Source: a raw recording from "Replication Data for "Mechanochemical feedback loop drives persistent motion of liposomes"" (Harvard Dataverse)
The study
The authors combine purified E. coli MinD, an ATPase that binds membranes with ATP, and MinE, which stimulates ATP hydrolysis and release of MinD, with cell-sized liposomes on a negatively charged supported lipid bilayer. There are no living cells. Paper defaults are 2.5 µM MinD, 5 µM MinE-His and 2.5 mM Mg-ATP; the record does not confirm them for this file.

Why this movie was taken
It is one of many recordings varying buffer salts, lipid phase separation and MinE tag position. Here the liposomes are phase-separated (DOPC/DOPG/DSPC/cholesterol), in 0 mM MgCl2 and 100 mM KCl. Panels, top to bottom: MinE (green), lipid (red), merge; these identities are inferred. The lipid dye labels the disordered phase, so ordered domains are dark. MinD is present but not shown. Confocal view from above; plane or projection unknown. 158 frames, 100 s apart, stamped 00:00:00 to 04:21:40 (h:min:s). Scale bar 5 µm; about 0.050 µm per pixel after 4x enlargement. Time of protein addition is unknown, so zero may not be the start of the reaction. It is an authors' rendering, probably cropped, with gamma 0.85 applied.

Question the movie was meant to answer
How do MinE and the lipid signal behave over time on phase-separated liposomes and the bilayer around them in this buffer, and do the liposomes change position or shape?

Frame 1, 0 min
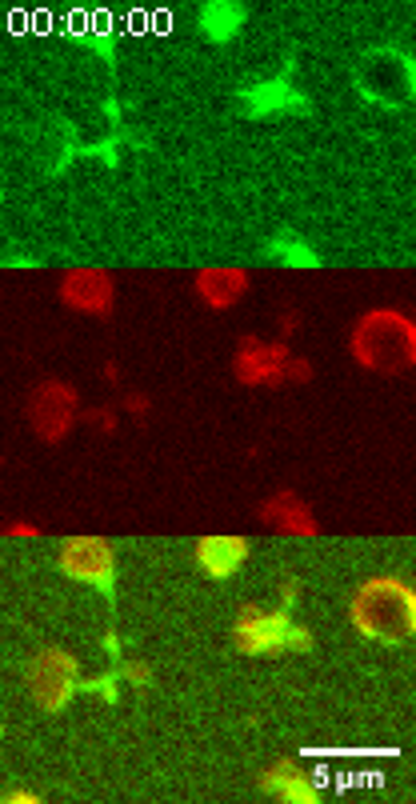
This is a stripped-down bacterial division-site system: MinD, MinE, ATP and liposomes on a negatively charged supported bilayer, with no cells. ATP-bound MinD dimerises and inserts its amphipathic helices into anionic membrane, then recruits MinE, which triggers hydrolysis and sends MinD back into solution. In other reconstitutions, this cycle produces travelling waves or quasi-stationary patterns [PMC6922632]. Here both bilayer and liposomes offer binding sites, and the liposome membranes can separate into ordered and disordered domains. The experiment asks whether Min binding redistributes, moves or reshapes these vesicles in KCl without added MgCl2.

MinE is already unevenly bound, so the reaction has probably been running for some time. On the large vesicle it marks an uneven rim around a lumen darker than the surroundings, as expected if protein binds the outer membrane and is largely excluded from the interior. MinE is concentrated over the clustered vesicles and along branched strands linking neighbours about 2–3 µm wide. Those strands carry little lipid dye apart from a few small, faint bodies, so they may be protein-rich assemblies, thin tethers, or dye-poor ordered membrane. The surrounding bilayer is not uniform either: beneath the noise, its MinE is faintly mottled, with MinE-poor spots about 1.4 µm apart, probably an early Min pattern. No wave is resolved. Clear lipid domains are not evident, and one frame cannot show motion.

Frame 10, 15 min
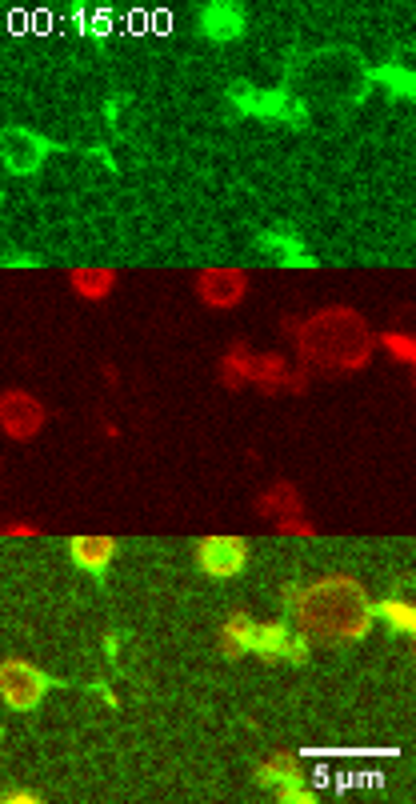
The liposomes are now moving and deforming while MinE shifts along their membranes. The large vesicle shows this best. For several minutes its rim carried a gap lacking both dye and MinE, possibly an ordered domain; MinD's helices would be expected to favour the disordered, DOPG-rich membrane. By about 13 min it had become a teardrop drawn out toward a MinE- and lipid-rich neighbour. It then rounded up roughly 2.5 µm from its starting position, against the vesicle cluster, with a weak MinE rim and a MinE-rich link to that neighbour. Lipid signal now fills its disc, which could mean flattening or a change in the height being imaged.

The left vesicle gained a sharper MinE rim and moved about 1.6 µm away from its strand junction. Its strand lengthened and thinned but held, favouring a membrane tether over a loose protein aggregate, while the junction's other link, to a vesicle at the field's edge, faded. The cluster stayed largely put, so a uniform flow is unlikely. Min-driven tension or changing adhesion is plausible, but thermal drift of weakly attached vesicles remains possible without a Min-free control.

On the bilayer, MinE is forming a fine mesh with MinE-poor patches about 1.4 µm across. The same patches persist for 5–10 min without a travelling front, so this is a quasi-stationary pattern, gaining contrast as MinE clears from the patches.

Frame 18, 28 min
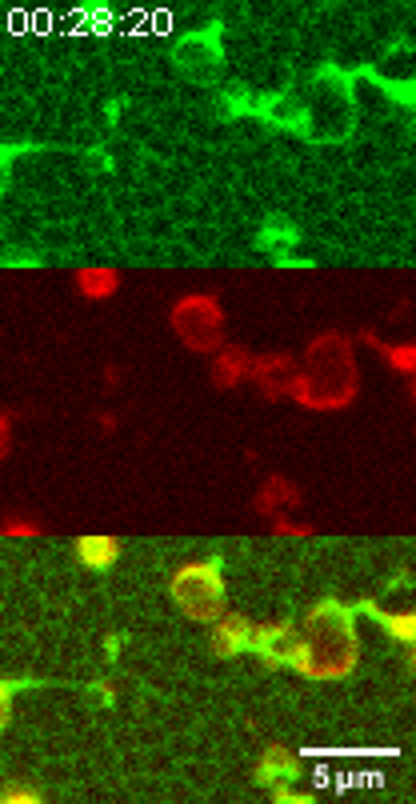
The vesicles are polarising as they move: each keeps its strongest MinE on the side facing its anchor while the rest of the body swings away. The upper vesicle shows this best. MinE first covered its disc, collected on one side by 20 min, and became a protruding, dye-poor knot as the vesicle shifted about 2 µm toward the cluster. The knot stayed near the vesicle's starting place, so it is probably an adhesion patch or tether base, though MinE-dense ordered membrane is also possible.

The large vesicle was stretched and angular at 20 min, became a smoother oval, then shifted mostly between 23 and 27 min to meet the end of the cluster. MinE now favours its tethered side and lipid dye its far side. Its longer, kinked link shows some dye, supporting a membrane tether. The left vesicle has nearly left view, but its strand still holds.

Local Min binding may be altering adhesion or tension, but MinE accumulating passively at contacts would look similar. The bilayer mesh persists without a travelling front, its MinE-poor patches now about 1.5 µm across and darker as MinE is lost from them.

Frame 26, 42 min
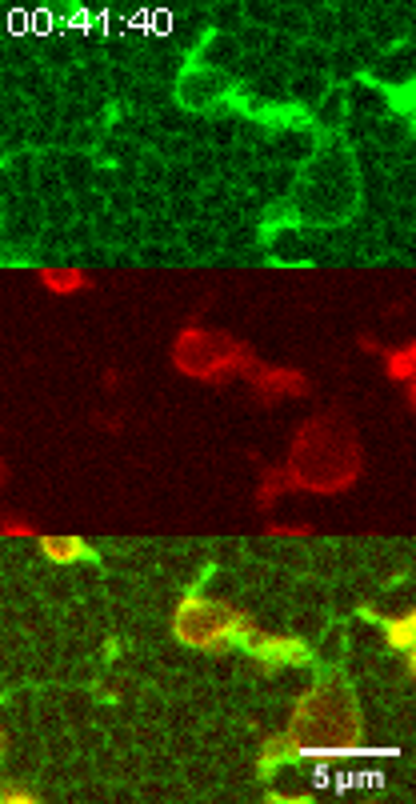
The vesicles are pulling away from their anchors and leaving MinE-coated membrane behind. The large vesicle stayed near the cluster until 30 min, then travelled about 3.7 µm to reach the MinE-rich body beyond it by 42 min. Behind it, MinE outlines a narrow, dye-poor neck, and the neck's outer line still runs thinly to the bright neighbour's strand. The neck could be ordered membrane continuous with the vesicle, or two thin tethers drawn out side by side.

The upper vesicle stretched toward the cluster, then rounded up against it. Its knot became a MinE-rich tether about 2 µm long whose far tip barely moved, favouring an adhesion site over a protein clump. Another vesicle moved differently, also with a MinE-rich tail behind it, which argues against uniform flow.

MinE thus stays with rear attachments, probably because Min proteins hold or accumulate on tether membrane; whether they drive the motion remains open. The left strand dimmed, perhaps through detachment or lost protein. On the bilayer, the MinE mesh is clearer, with patches about 1.6 µm across; its lines shift and rejoin over some 10 min, as expected if MinE keeps exchanging.

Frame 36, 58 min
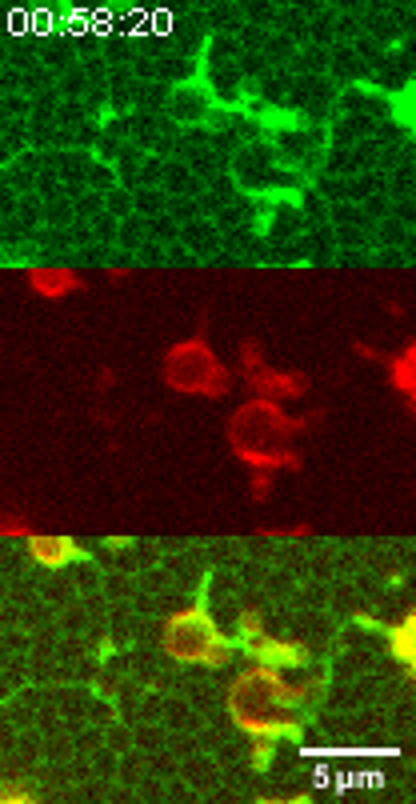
The large vesicle has turned sharply and swung past its new anchor, the MinE-rich body it reached by 42 min. That body barely moved while the vesicle became angular by 47 min, flattened into a pouch by 55 min, and rounded up about 3.3 µm away. It moved mostly sideways, ending only about 1 µm nearer the cluster. MinE thickened along the contact between 45 and 50 min and then stayed there, with bright lipid dye. This patch is therefore probably disordered membrane with extra adhesion or folding, rather than an ordered domain.

The opposite rim lost dye, while MinE still marks a strand near its former path. That side may be an ordered domain or membrane drawn into a tether. The sharp turn weakens steady drift as an explanation, but adhesion and tether recoil could act without Min-driven force.

The upper vesicle's lipid body separated from the cluster, but its MinE-rich bridge and tether persist. The left strand is again distinct and now has an extra arm, which may be a line of the bilayer's MinE mesh, so its earlier dimming was not lasting detachment. The mesh itself keeps patches about 1.6–1.7 µm across, so it is coarsening slowly at most.

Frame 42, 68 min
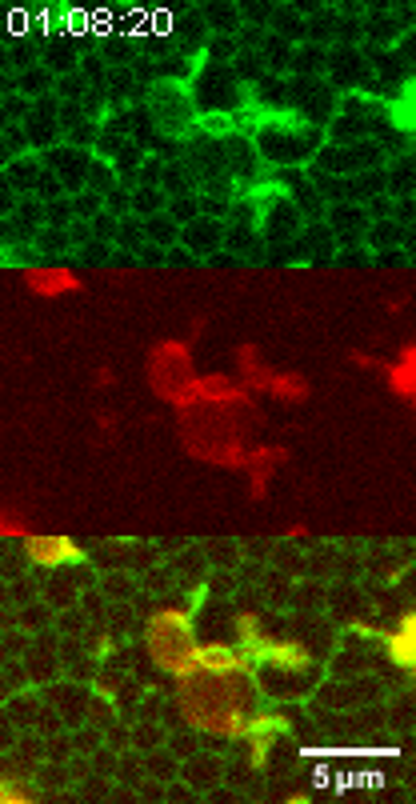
The bilayer's MinE mesh is now sharpening and coarsening quickly. MinE-poor patches, about 1.6–1.7 µm wide at 58 min, reach about 2 µm as the honeycomb clears, mainly after 63 min. The patches lose about half their remaining signal while the lines hold nearly steady, so MinE is disappearing from the patches more than it is building on the lines. No front visibly travels, resembling quasi-stationary Min patterns seen in other reconstitutions [PMC6922632], where continuous binding and release can maintain fixed-looking patterns. Focus moving closer to the bilayer probably contributes to the darkening, because the vesicles' sharp rims fade at the same time; focus alone would not enlarge the patches.

The large vesicle squeezes between the cluster's bridge and its lower anchor, moving about 2.2 µm, mostly after 63 min. Its MinE strand runs clearly to the bright neighbour and bends around the vacated area as the vesicle leaves, consistent with a membrane tether. The upper vesicle elongates as the large one arrives, suggesting crowding. Between them, MinE and dye outline a small ring, probably separating contacts or tethers. The anchor stays put; the mesh does not establish Min-driven motion.

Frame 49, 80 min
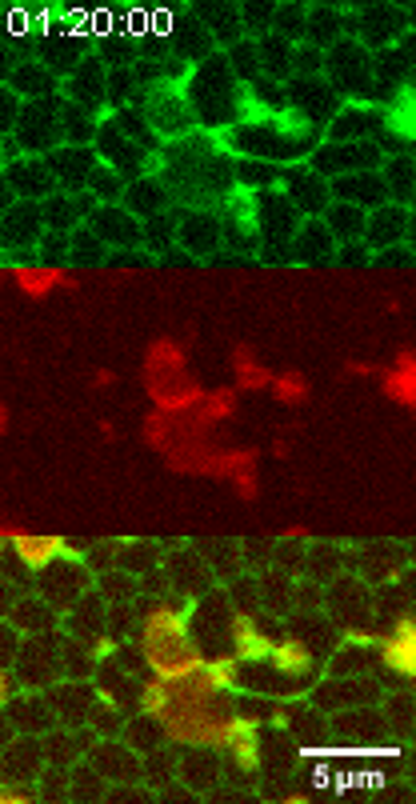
The Min mesh on the bilayer is coarsening as the liposome contacts rearrange. MinE-poor patches now commonly span about 2–2.5 µm, and MinE lines between them are sharper. The mesh blurred near 73 min and recovered by 77 min, probably through focus, so line sharpness alone is weak evidence; the larger spacing suggests that ongoing binding and release is merging or enlarging patches. No front travels.

The large vesicle shifted only about 1 µm, away from its lower anchor's outer arm, and from 73 min grew a MinE- and dye-bearing lobe toward the vacant bilayer. The small ring above it collapsed into a dense MinE knot by 73 min, and the strand to the bright neighbour now springs directly from that knot in a smooth arc, as expected if contacts merged and the tether relaxed.

The anchor was not immovable: its body crept along with the vesicle, while the arm separated by 77 min, leaving a small dot near its old tip. The arm probably snapped or beaded under tension, with or without Min-driven force.

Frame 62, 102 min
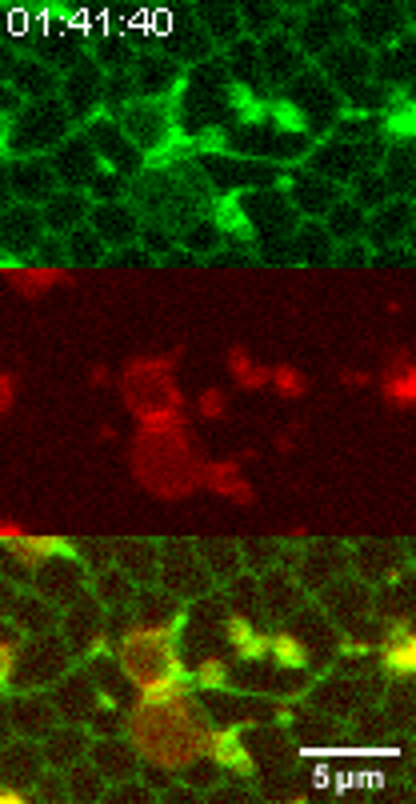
The two touching vesicles are relaxing into rounder bodies while their MinE collects at the contact. The large vesicle loses its lobe and angular outline, then moves about 1.5 µm away from the knot. It becomes a smooth teardrop whose narrow end still meets its lower anchor. The upper vesicle rounds up by 87–90 min, then broadens and shifts the same way after 95 min, with its MinE-rich tether trailing at the edge it is leaving.

A small MinE-rich bleb beside the large vesicle moves up to the contact by 90–95 min, and the contact becomes a thick MinE band. The lipid dye stays brightest there, consistent with stacked disordered membranes, with no clear sign of fusion. As the vesicles withdraw, the old knot resolves into a small lipid body that still carries the strand to the bright neighbour. Membrane tension and tether recoil could explain this; active Min forcing is not required.

The bilayer's MinE mesh coarsens a little more, from about 2.3 to 2.5 µm, without a travelling front. The anchor's broken arm still points at its stationary dot, favouring a thinned, beaded tether over a clean snap.

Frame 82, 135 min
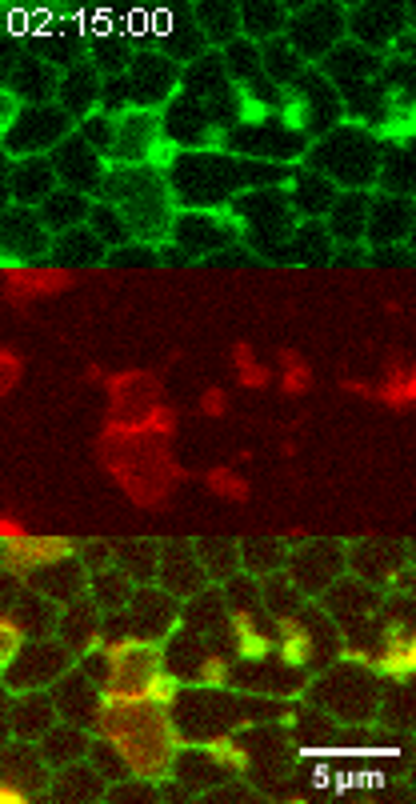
The large vesicle is peeling away from its lower anchor, and MinE is leaving much of the contact between the two vesicles. The anchor body stays nearly still while the vesicle narrows and elongates until about 123 min. The vesicle then shortens and turns angular by 135 min, shifting about 1.4 µm in all. A thin MinE-rich arm now spans the gap, most likely a tether drawn from their former contact.

At the vesicle-vesicle contact, the MinE band opens into a small ring, then by 130 min condenses into a knot at one edge, where the strand to the bright neighbour attaches. The remaining interface broadens and stays dye-bright with only a thin MinE line, so the two vesicles are still touching, not visibly fused. Close apposition may be squeezing Min proteins out.

The mesh has stopped coarsening: its typical patch stays near 2.5 µm, and the same lines persist for 20 min or more with no travelling front. MinE exchange may have reached a preferred spacing, or protein or ATP may be limiting. Some lines meet vesicle corners and strands, suggesting attachments locally guide the pattern, though it might instead pull on them. The anchor's arm reaches its dot again, further evidence against a clean snap.

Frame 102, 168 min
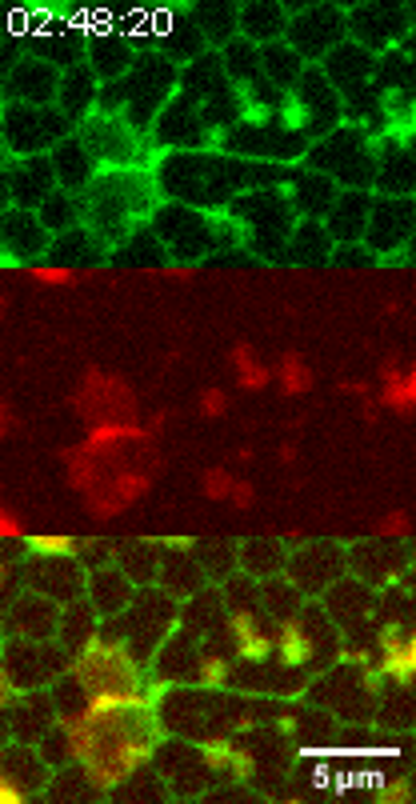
The vesicle pair is still working against its attachments, in two phases. Until about 147 min the large vesicle shortens and rounds up, its side bulging back toward the lower anchor, while the upper one is reduced to a low cap by 152–157 min. Between about 145 and 157 min the large vesicle's dye rim sharpens while the bilayer mesh stays equally sharp, so its own shape or height has probably changed, rather than the focus. Then, mostly after 157 min, both swing away from the anchor by about 1–1.5 µm and the upper vesicle spreads out again.

As they leave, MinE builds along the trailing flank, joining the knot, the anchor's arm and the strand to the bright neighbour into one dye-poor edge. The upper tether's tip has not moved, yet its base now runs to the knot. These links therefore probably behave as one tensed membrane frame that Min proteins coat, rather than as separate clumps; ordered membrane could also explain the weak dye.

MinE has returned to the vesicle-vesicle contact as a thick band, so the earlier idea that tight apposition squeezes it out now looks weak. The anchor's lipid resolves into two bodies. The mesh keeps its patch size, about 2.5 µm, and rearranges slightly without sending out a front.

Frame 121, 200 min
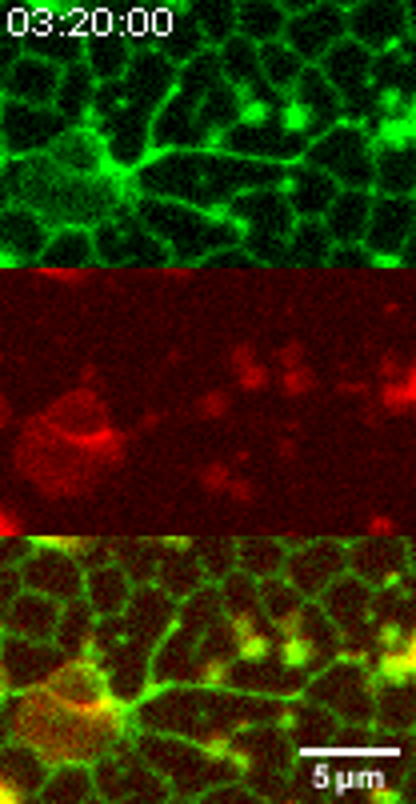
The vesicle pair keeps retreating from its attachments, drawing the MinE-coated frame out into a stem. The large vesicle first tapers, then becomes compact between 183 and 190 min, then broadens as it shifts away; it ends about 2 µm from its 168 min position, while the upper one follows as a domed cap. The junction of upper tether and strand barely moves, so its link to the vesicles lengthens. Faint dye along this link favours drawn-out membrane over a bare protein strand. The anchor's arm lengthens too.

At the vesicle-vesicle contact, MinE thins from about 178 min and concentrates in a knot at the trailing edge by 190 min, while the contact stays dye-bright. Since this repeats the 130 min sequence, I dismissed exclusion by tight apposition too readily; preferential Min binding at the tether base could also explain it.

Mesh lines re-form on the bilayer the vesicles vacate, without a travelling front, consistent with continued Min exchange there. Whether Min activity pulls the pair remains unproven.

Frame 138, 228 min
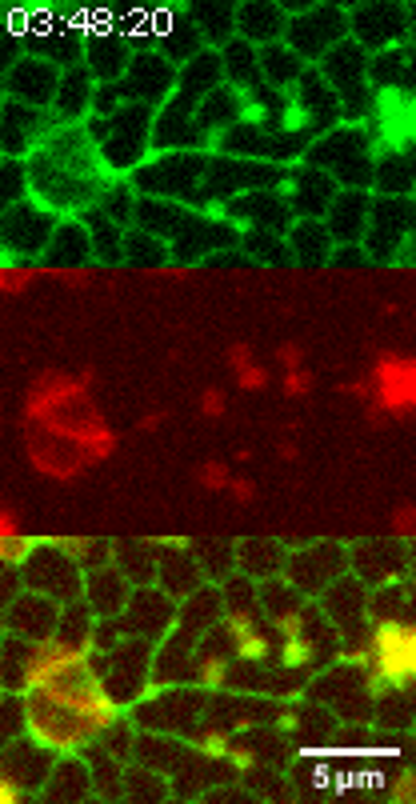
The vesicle pair has stopped retreating and is compacting against its attachments. The knot and strand junction hold almost still, while the large vesicle's free side draws in by roughly 0.6–0.9 µm, mostly by 213 min. Tether pull may now balance whatever drew the pair away. The upper vesicle loses its clear dome and slants along the larger one. A dye-bright line still separates them, so there is no sign of fusion.

MinE gathers on the flank facing away from the knot, tracing it by 205–210 min and thickening into a crescent on its lower part. The crescent lies at the outer edge of the lipid signal and meets mesh lines, so it could be bilayer-bound Min proteins collecting at the contact line, or dye-poor ordered membrane. Either way, my emphasis on MinE enrichment at the tethered side was too narrow.

By 228 min the bright neighbour abruptly enlarges in both MinE and lipid, probably because a liposome landed, collapsed or entered focus there. The mesh barely changes.

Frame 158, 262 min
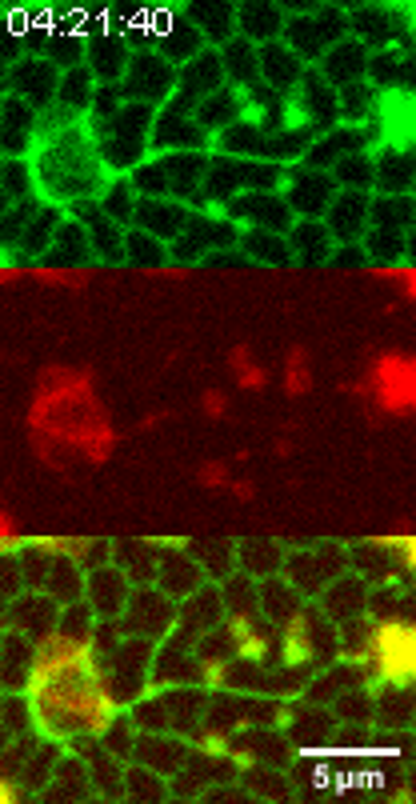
The vesicle pair has settled against its attachments, and the main change is now MinE redistribution. MinE extends its crescent up the flank facing away from the knot, reaching the contact with the upper vesicle by 240–245 min and forming a thick, nearly continuous arc by 250–257 min. The arc's upper part now lies along the dyed membrane edge, while its lower part remains dye-poor. Bilayer contact-line accumulation alone may therefore be insufficient; MinE probably also coats the vesicle flank, although ordered membrane remains possible below.

The large vesicle draws in its free flank by only about 0.3 µm, and the upper vesicle narrows. Their dyed contact blurs but persists, giving no clear evidence of fusion. The knot, strands and mesh keep their layout, but the mesh brightens by roughly a tenth. The arc brightens more than the mesh does, so it reflects local enrichment as well as a general rise in MinE signal.

By the end, the system has moved and reshaped liposomes alongside MinE redistribution. Min oscillations inside liposomes can deform them, whereas MinD binding alone did not [PMC6823393], so a Min contribution is plausible; this movie alone cannot separate it from adhesion and tether tension.

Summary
ATP-bound MinD attaches to anionic membrane and recruits MinE, which triggers hydrolysis and MinD release. MinD is unseen here, so this cycle is inferred. At 0 min, MinE already coated the liposomes and dye-poor strands linking them, and formed a faint, fine mesh on the bilayer. Between 15 and 58 min the vesicles stretched, rounded up and moved, trailing MinE-rich tethers from attachments that stayed put; the large vesicle turned sharply at its second anchor. The mesh's MinE-poor patches grew from about 1.4 µm to 1.6–1.7 µm by 58 min, 2 µm by 68 min and 2.5 µm by about 102 min, then stalled, without a travelling front. The large vesicle, paired with the upper one, withdrew until about 200 min, drawing out a MinE-coated frame. By 228–262 min the pair had nearly stopped, still without clear evidence of fusion, while MinE spread along its outer flank. The large vesicle ended roughly 16 µm from its start.

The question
The movie answers partly. It clearly shows position and shape changes: compare the large vesicle at 0, 42, 80, 168 and 262 min. MinE on the bilayer goes from a faint, slowly rearranging mesh to a coarse, nearly fixed one, mainly by clearing from the patches, and concentrates on strands, knots and vesicle contacts. Lipid dye follows vesicle bodies and contacts, is weak on most strands, and never clearly reveals ordered domains, so any effect of phase separation is unresolved. The cause of motion is unanswered. The mobile vesicles here ended displaced broadly the same way while the cluster stayed put, so flow acting on weakly attached vesicles is possible. Yet a vesicle in another field of this run travelled about 20 µm nearly at right angles, if the fields share orientation, which argues against one uniform flow. There is no Min-free control. Elsewhere, Min oscillations inside liposomes deform them whereas MinD alone does not [PMC6823393], so a Min role is plausible.

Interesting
1. MinE-rich, dye-poor strands persist for hours and join mesh lines at vesicle corners. They could be Min-coated membrane tethers that template the mesh, or ordered membrane. I am confident of the association, moderately of tethers. Adding an ordered-phase dye, photobleaching MinE and lipid, and laser-cutting strands to look for recoil would test this.

2. Mesh patches enlarge, then stall by about 102 min. Exchange may reach a preferred spacing, or ATP or protein supply may limit it. Coarsening is fairly certain despite focus changes; the cause is not. Part of the sudden darkening of patches at 63–70 min also occurs in another field of the run, so it is probably refocusing or a run-wide change. Single-molecule dwell times, imaging MinD in the mesh, and late ATP or MinE addition would help.

3. The large vesicle's dark lumen and sharp rim (0 min) give way to a disc filled with MinE and lipid signal from about 68 min, although a dye rim returns at 145–157 min. It may be spreading on the bilayer, but a lower focal plane is at least as likely: z-stacks from a related run show vesicles that look like filled discs near the bilayer yet stay tall above it. My confidence in spreading is low. Z-stacks or interference reflection, with and without MinD or ATP, would separate these.

